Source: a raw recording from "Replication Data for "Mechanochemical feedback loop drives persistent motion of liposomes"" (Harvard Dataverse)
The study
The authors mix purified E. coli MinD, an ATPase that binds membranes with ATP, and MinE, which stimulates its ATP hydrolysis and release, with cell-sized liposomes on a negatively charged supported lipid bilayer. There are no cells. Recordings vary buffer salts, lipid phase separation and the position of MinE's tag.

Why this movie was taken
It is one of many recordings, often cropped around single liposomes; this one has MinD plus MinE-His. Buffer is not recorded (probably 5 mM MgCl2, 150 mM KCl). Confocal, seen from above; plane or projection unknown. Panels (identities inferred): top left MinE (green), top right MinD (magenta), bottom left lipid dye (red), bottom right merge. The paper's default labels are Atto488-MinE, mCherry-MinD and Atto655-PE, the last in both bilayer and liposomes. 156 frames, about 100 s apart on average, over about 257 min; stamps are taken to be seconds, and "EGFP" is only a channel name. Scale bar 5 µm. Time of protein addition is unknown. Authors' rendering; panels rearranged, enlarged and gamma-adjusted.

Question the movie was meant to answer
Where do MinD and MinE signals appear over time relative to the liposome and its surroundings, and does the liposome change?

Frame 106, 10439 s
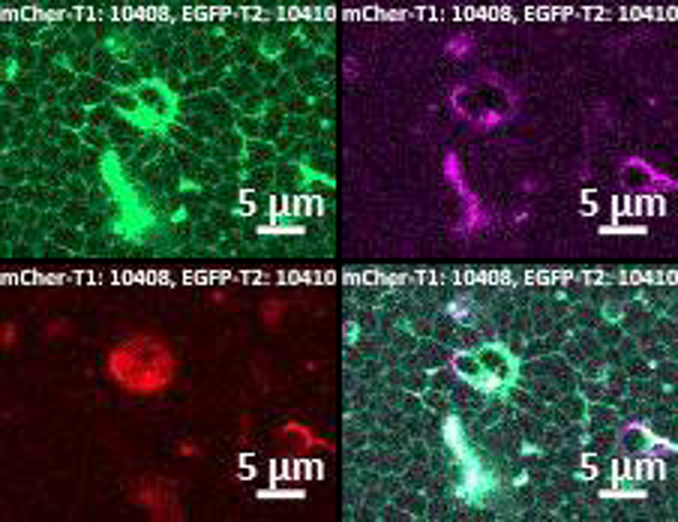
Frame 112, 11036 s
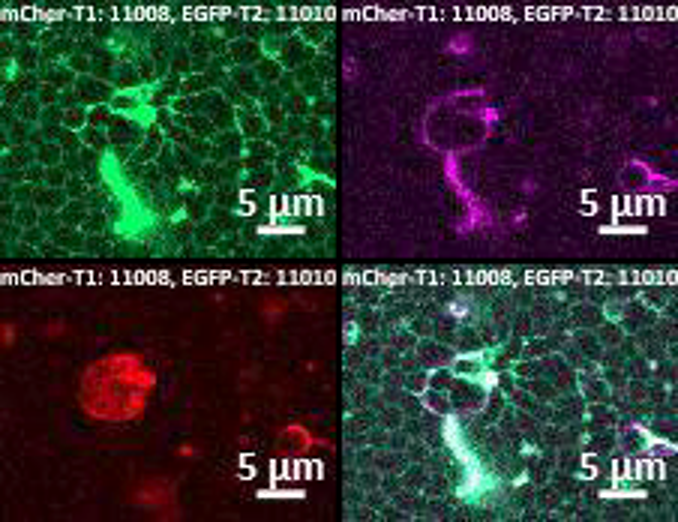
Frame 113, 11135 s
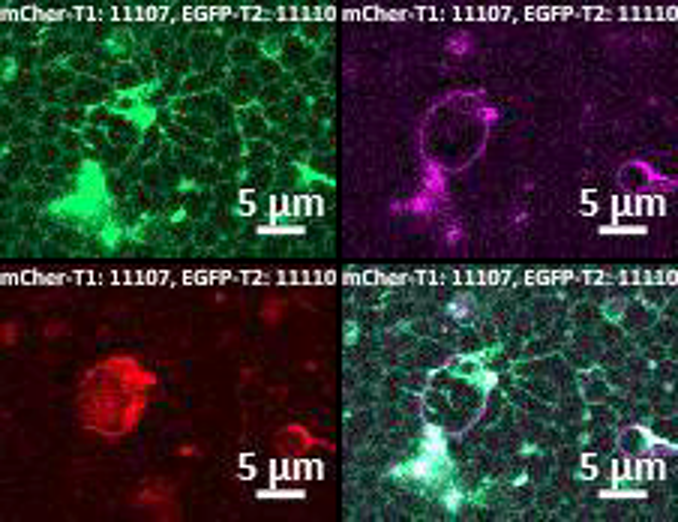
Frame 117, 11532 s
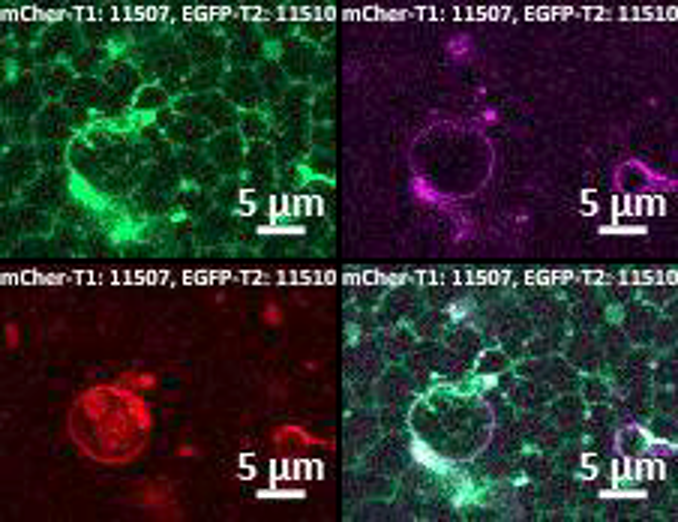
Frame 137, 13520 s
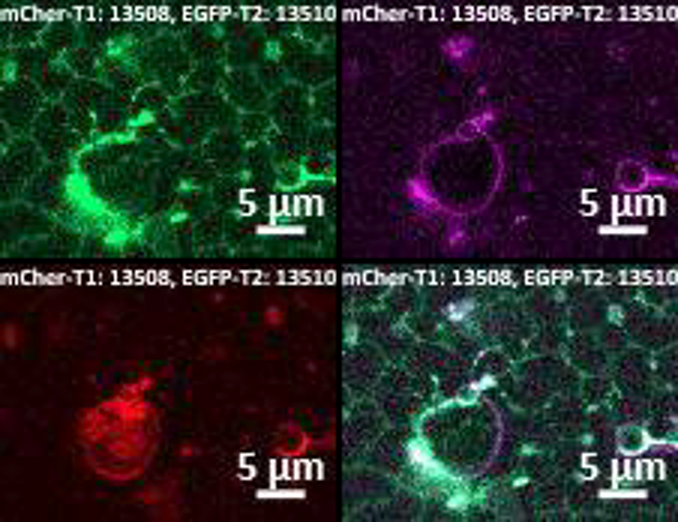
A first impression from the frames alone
Field-wide abrupt coarsening of the MinE honeycomb after nearly two hours at a fine spacing. Seen: the mesh keeps a spacing of about 2-2.5 µm from about 2500 s, then between about 11008 and 11507 s cells grow to over 4 µm everywhere and MinE between strands dims. Thereafter spacing stays near 4 µm to the end. A sudden change of preferred length suggests a threshold, such as falling ATP, a changed MinE:MinD ratio or a conformational switch. The liposome section, branched body and field-edge vesicle change shape in the same few frames, so a small refocus or sample disturbance must be excluded first.

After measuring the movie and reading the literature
Steady protein mesh abruptly becomes coarser
In one recording, a honeycomb of the bacterial protein MinE that had kept about the same spacing for roughly two hours lost about half its cells within some ten minutes and stayed coarser, while the diffuse MinE and MinD signal also fell; the cause is not known.

MinD and MinE-His on a supported bilayer can form a nearly static honeycomb. In this one recording (1 event, 1 movie; 0 of 2 other movies measured), the MinE honeycomb kept 43-47 counted cells in 244 um2, a spacing near 2.3 um, from frame 41 to 111. Between frames 112 and 116, about 400 s, the count fell from 42 to 23 and later stayed at 20-23, a spacing of 3.3-3.5 um. Watershed areas and spectral length agree on the change, although the right-hand spectral length later drifts back, and cell sizes become mixed. The observation is confirmed at about 1.4-fold, smaller than the first reader estimated.

Tests that the cause would need (z-stacks, focus logs, ATP, salt and protein levels, a repeat run) could not be run. The file is the authors' cropped, enlarged and gamma-adjusted rendering of an unknown plane or projection. A small focus change or change of sampled depth could lower the haze and soften strands, and blur of 0.48 um alone would halve the count. Such blur would however leave contrast 29 and fine detail 2.1, where the later mesh has 40 and 5.3, down from 45 and 8.2. Fixed objects do not shift in xy, dimming alone does not remove cells, and intermediate frames exist. I therefore hold the coarsening to be real, with mild defocus possible on top and about 15% left for a focus artefact.

How cells are lost is not settled. New strands lie on old ones slightly more than chance, but old strands do not survive more than in the range of shifted masks, so I do not claim merging.

Diffuse MinE and MinD signal falls over the same frames, lipid less at first. A small loss seems to start before frame 112, but the lead is weak. The liposome and a bright body change together with the mesh; yet equally large liposome jumps at frames 43 and 64 left spacing nearly unchanged. A change in solution conditions is the best inference, about 50%; an unrecorded intervention is next.

The nearest paper opened, a review (PMC6803595), describes quasi-stationary MinDE meshes, dependence on protein concentration and probably ionic strength, and temporally separated patterns. What remains is one abrupt change of mesh spacing after about two settled hours, not met in the passages read. The source paper itself could not be read, and the record does not mention it.

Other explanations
1) Intervention, dilution, leak or other external change near frames 106-117: about 25%. FOR: both proteins dim, and liposome, bright body and mesh change from frames 112-113. AGAINST: regular time stamps, no xy shift, change spread over several frames. It overlaps with the favoured account but would be experimenter-caused.
2) Refocus or z drift: about 15%. FOR: MinD contour of the liposome enlarges at frame 112; pedestal and fine detail fall; 0.48 um blur can halve the count; early mesh blurred 0.32 um correlates better with the later mesh (0.54 against 0.45 unblurred). AGAINST: contrast 40 and detail 5.3 are well above the 29 and 2.1 that such blur leaves; intermediate frames over 113-116; no xy shift.
3) Local trigger by the liposome or moving body: about 8%. FOR: coincidence at 112-113; left spectral length rises before right. AGAINST: no ordered front in 7 tiles, crossovers 113-115; liposome jumps at frames 43 and 64 are as large (18.6, 18.2 against 15.1) with mesh correlation 0.86-0.87 and spacing nearly unchanged (left 1.99-2.15).
4) Bleaching or display scaling alone: about 2%. AGAINST: dimming does not change the count.

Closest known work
NEAREST: PMC6803595 (review, opened at passages): quasi-stationary MinDE spots, mesh and labyrinths that 'usually only undergo subtle and slow changes'; type depends on protein concentration and probably ionic strength; multistability with spatially or temporally separated patterns; traveling-wave wavelength rises with salt. Same: proteins, mesh, temporal switching. Left as new: one abrupt change of mesh spacing after about two settled hours, not met in the passages read.
PMC8155659 (opened at passages): MinE-His stationary labyrinths and spots; patterns coexist or switch, but between dynamic and stationary types.
PMC9388104 (opened at passages): total densities and bulk height control the pattern; lists mesh-like patterns; cites interrupted-coarsening theory; no such time course in the passages.
PMC7986748 (opened at passages): matching buffer, salt-dependent membrane spreading; no mesh result in the passages.
PMC6922632 (opened at passages): quasi-stationary patterns with minimal MinE. PMC5473585 (opened): passages not relevant. The primary study behind the review's mesh (its ref. 94) was not found and not read.

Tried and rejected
Lateral drift, pure dimming and a travelling front were tested and not supported. Blur alone explains the count but not the retained contrast and detail; mild blur in addition stays possible. Liposome jump as sufficient cause: jumps at frames 43 and 64 do not coarsen the mesh.
Measurements against my reading: fine detail fell 35% and contrast 45 to 40, though another contrast measure held at 50-53 until frame 118 before falling to 39; strand inheritance is weak in one direction and absent in the other, so 'merging' is withdrawn; right spectral length returns toward 3.0 um; one of two bodies dimmed; the dimming lead is weak; mesh correlation over six frames is lower at frames 57-59 (0.69-0.71) than at 113 (0.72), without coarsening, so this metric is not specific.

